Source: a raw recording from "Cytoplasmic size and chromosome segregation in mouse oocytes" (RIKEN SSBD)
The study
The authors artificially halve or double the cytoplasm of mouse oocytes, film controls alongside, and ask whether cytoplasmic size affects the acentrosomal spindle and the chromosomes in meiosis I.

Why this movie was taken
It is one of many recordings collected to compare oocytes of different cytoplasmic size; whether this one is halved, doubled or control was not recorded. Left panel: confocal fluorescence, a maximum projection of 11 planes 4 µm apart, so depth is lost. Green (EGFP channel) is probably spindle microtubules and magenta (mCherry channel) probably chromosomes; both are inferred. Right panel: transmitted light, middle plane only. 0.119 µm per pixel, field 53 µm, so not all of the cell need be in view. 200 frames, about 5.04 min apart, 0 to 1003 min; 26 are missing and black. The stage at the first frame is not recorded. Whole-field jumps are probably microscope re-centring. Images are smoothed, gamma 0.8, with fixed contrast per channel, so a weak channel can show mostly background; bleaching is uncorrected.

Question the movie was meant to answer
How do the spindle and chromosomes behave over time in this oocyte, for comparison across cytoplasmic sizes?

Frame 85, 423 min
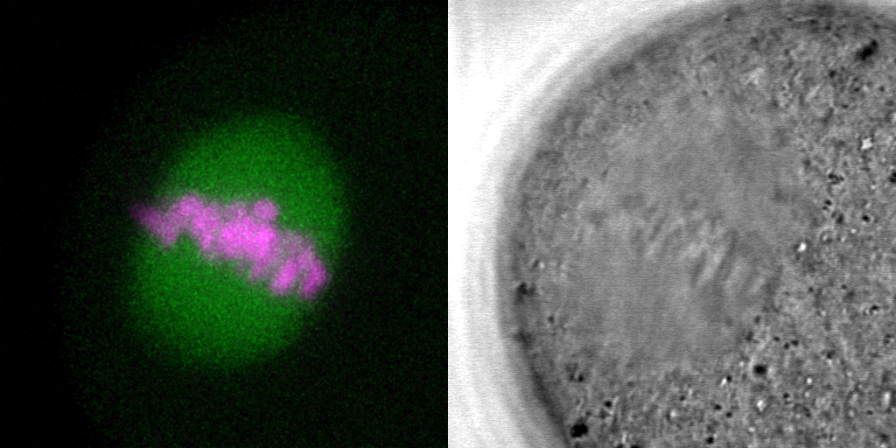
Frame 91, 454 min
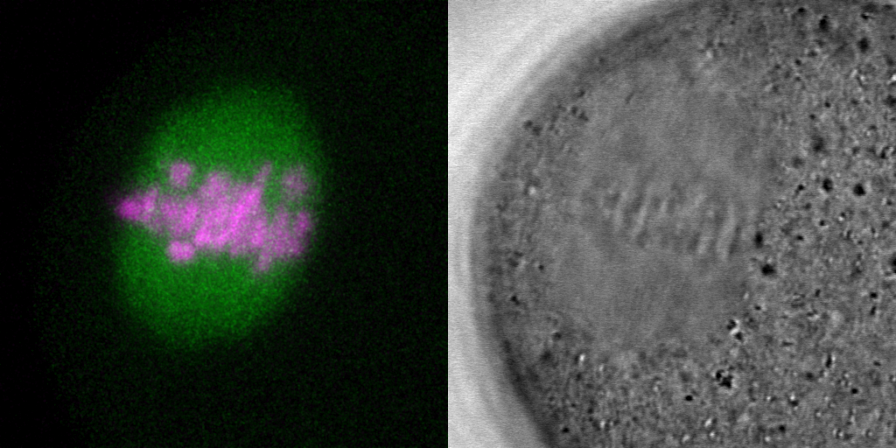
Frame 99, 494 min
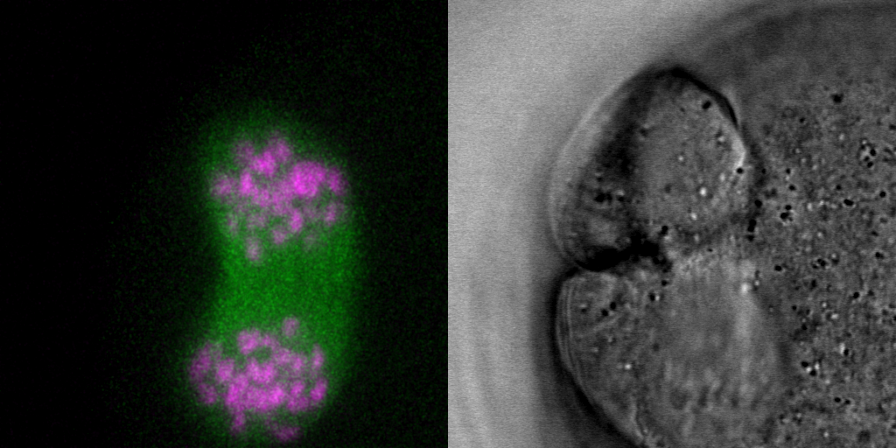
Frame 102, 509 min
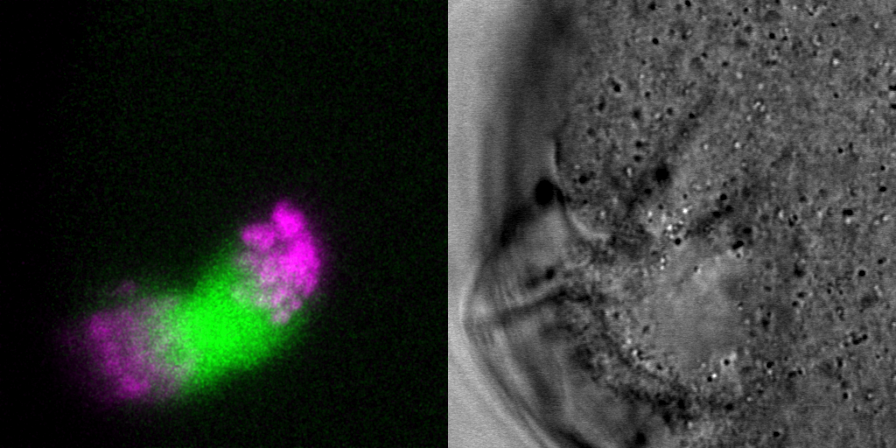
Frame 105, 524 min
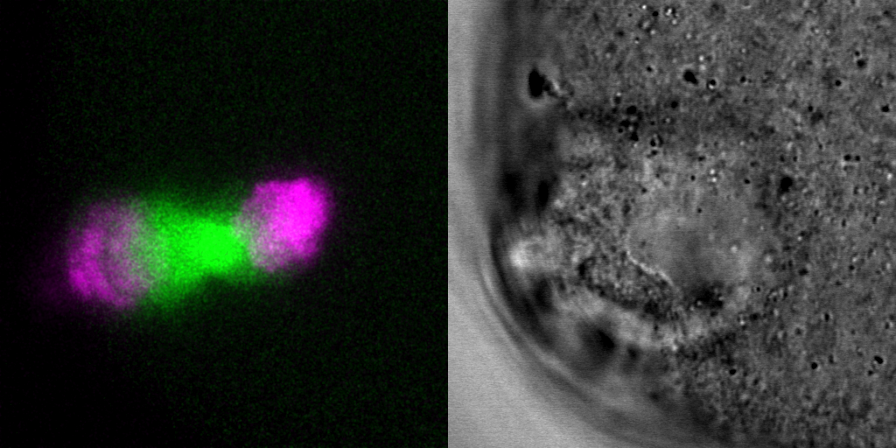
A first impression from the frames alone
The spindle turns slowly in the same sense in meiosis I and meiosis II, reversed only by the anaphase turn. Seen: between about 393 and 484 min the meiosis I belt swings roughly 60° in one sense. The new meiosis II spindle turns about 50° in that same sense at 595-620 min, then nearly half a circle at 650-937 min, while the adjacent cortex keeps its place. My rough estimate is about 0.6° per minute in both slow phases. The fast turn at 494-524 min runs the opposite way. Established: mouse eggs normally anchor the meiosis II spindle through polarised actin and cytoplasmic flow. Inference: a lasting circulating flow or cortical torque may turn a weakly anchored spindle across two divisions. In-plane rolling of the oocyte should also carry the spindle along the cortex, which is not seen. Three-dimensional rolling could still contribute, and an axis seen in projection can mislead. No earlier note compares the rotation sense across divisions.

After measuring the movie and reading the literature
Egg's second spindle slowly turns half a circle
In one mouse egg the second meiotic spindle swung through about 160 degrees in five hours and then stopped, but whether the spindle or the whole egg turned is not settled, and the only other readable egg turned the other way in the image.

What could not be tested comes first: from these projections I cannot tell a spindle swivelling in place from an egg rolling about the line through its spindle. The claim of one sense through two divisions fails in the only other egg readable in both.

After the first division a mouse egg builds a second spindle under its surface and waits. Actin and flow hold it close and parallel to the cortex (PMC8448345). The first reader proposed a lasting torque across both divisions.

The meiosis II turn is real in this egg. Outline and plate, fitted separately, turned 156° and 162° counter-clockwise over frames 130-187; all eleven five-frame steps agree, and the turn then stops. The spindle's direction from the fitted cell centre held near 160°, so simple rolling in the image plane fails.

The late meiosis I turn is there, but outline and plate give 37° and 68°, and part may be cell movement. It was absent in two of two readable sister eggs.

The link between them is weak. The turn at 595-620 min follows a brief swing the other way, though on a spindle still being rebuilt. An earlier reversal I had counted does not stand, because plate and outline disagree. In sister egg L1 the second spindle turned about 90° clockwise, at half the speed. Image sense depends on which side of the egg the spindle lies, so L1 does not disprove a handed cortex; but two agreeing episodes in one egg are an even chance.

I favour yaw beneath a sloping cortex, at about even odds. The plate looks thicker when the axis points to the visible edge, and thins again, as tipping in depth would give; rolling about the same line would do so too. Spindle length does not favour the model over a time trend, and evidence for off-equator imaging is mixed. Texture near the spindle hints, inconclusively, that some cytoplasm turns with it.

L1 is an uncertain second case. Its polar-body chromosomes did not follow the turn in the image plane, but their separation halved and the polar body came face-on, so rolling in depth probably contributed.

Projection could exaggerate the angle, but two readouts agree over a half-turn and the spindle never appears end-on. Five-minute frames hide flow; contrast scaling and re-centring cannot rotate an axis.

The source abstract does not report this; its full text was unread. PMC8448345 describes rotation after activation, with no predetermined direction. Ten searches found no measurement of slow turning during arrest. What remains is one clear turn, one doubtful companion, and no tested cause. Original z-stacks would decide it.

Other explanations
1. Lasting flow or cortical torque across both divisions (first reader), about 10%. For: same image sense late in meiosis I and in meiosis II of 1 egg. Against: brief opposite swing at frames 117-119, abrupt stop after 187, opposite image sense in L1 (1 of 1). Caveat: image sense flips if a spindle lies on the other side of its egg, so L1 does not disprove a handed cortex. Flow not measurable at 5-min spacing.
2. Whole-egg rolling, about 30%. Rolling in the image plane should carry the spindle round by 160° and does not; rim texture peaks at -0.75° per frame (bootstrap -2.5 to +1.25), not +3°, but the correlation is 0.10 at 0 and 0.08 at +3° and may reflect fixed shading. Rolling about the line through the spindle is open; the polar body is out of view by frame 130. In L1 the line joining two polar-body chromosome groups turned only from -20 to -13° (extreme -28°) while the spindle turned about 90°, but their separation fell from about 27 to 13 µm and the polar body came face-on, so rolling in depth, or polar-body reshaping, is likely there.
3. Short-lived local actin force or flow in meiosis II: a possible driver of yaw, not a competitor; untested.
4. Projection alone, about 10%: could exaggerate the angle; two readouts over a half-turn, never end-on, make it unlikely as sole cause.
5. Chance: two episodes agree in sense half the time.

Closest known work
Nearest opened: PMC8448345. Same: mouse metaphase II spindle kept close and parallel to the cortex, with streaming; rotation direction at anaphase II not predetermined; with a PLK1 inhibitor 10/35 spindles 'spin around the cell periphery'. Different: that rotation tips the spindle from parallel to perpendicular, or carries it round the periphery, after activation. Left as new, if the turn is the spindle's own: slow turning during arrest with place held. I read passages, not the whole paper.
PMC6063951 (opened): bivalent orientation on meiosis I spindles; not whole-spindle turning.
PMC11423871, PMC9993042, PMC6959240: abstracts or openings only; slow turning not mentioned.
The paper on Arp2/3-driven streaming was searched for by title and not returned.

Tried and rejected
Texture tracking outside the spindle, twice: correlations 0.01-0.06 in the cytoplasm, wide bootstrap intervals, so no decision on flow or rolling. Positive control: chromosomes peak at +3° per frame (r 0.92); transmitted texture inside the spindle peaks at +4 to +5° (bootstrap 1.5-8.0).
Sloping-plane model from spindle length: no better than a time trend. Off-equator test by green edge: negative.
Withdrawn from my first version: the frames 36-77 reversal (plate and steps disagree), and the statement that L1's turn was not rolling (polar-body separation halves).

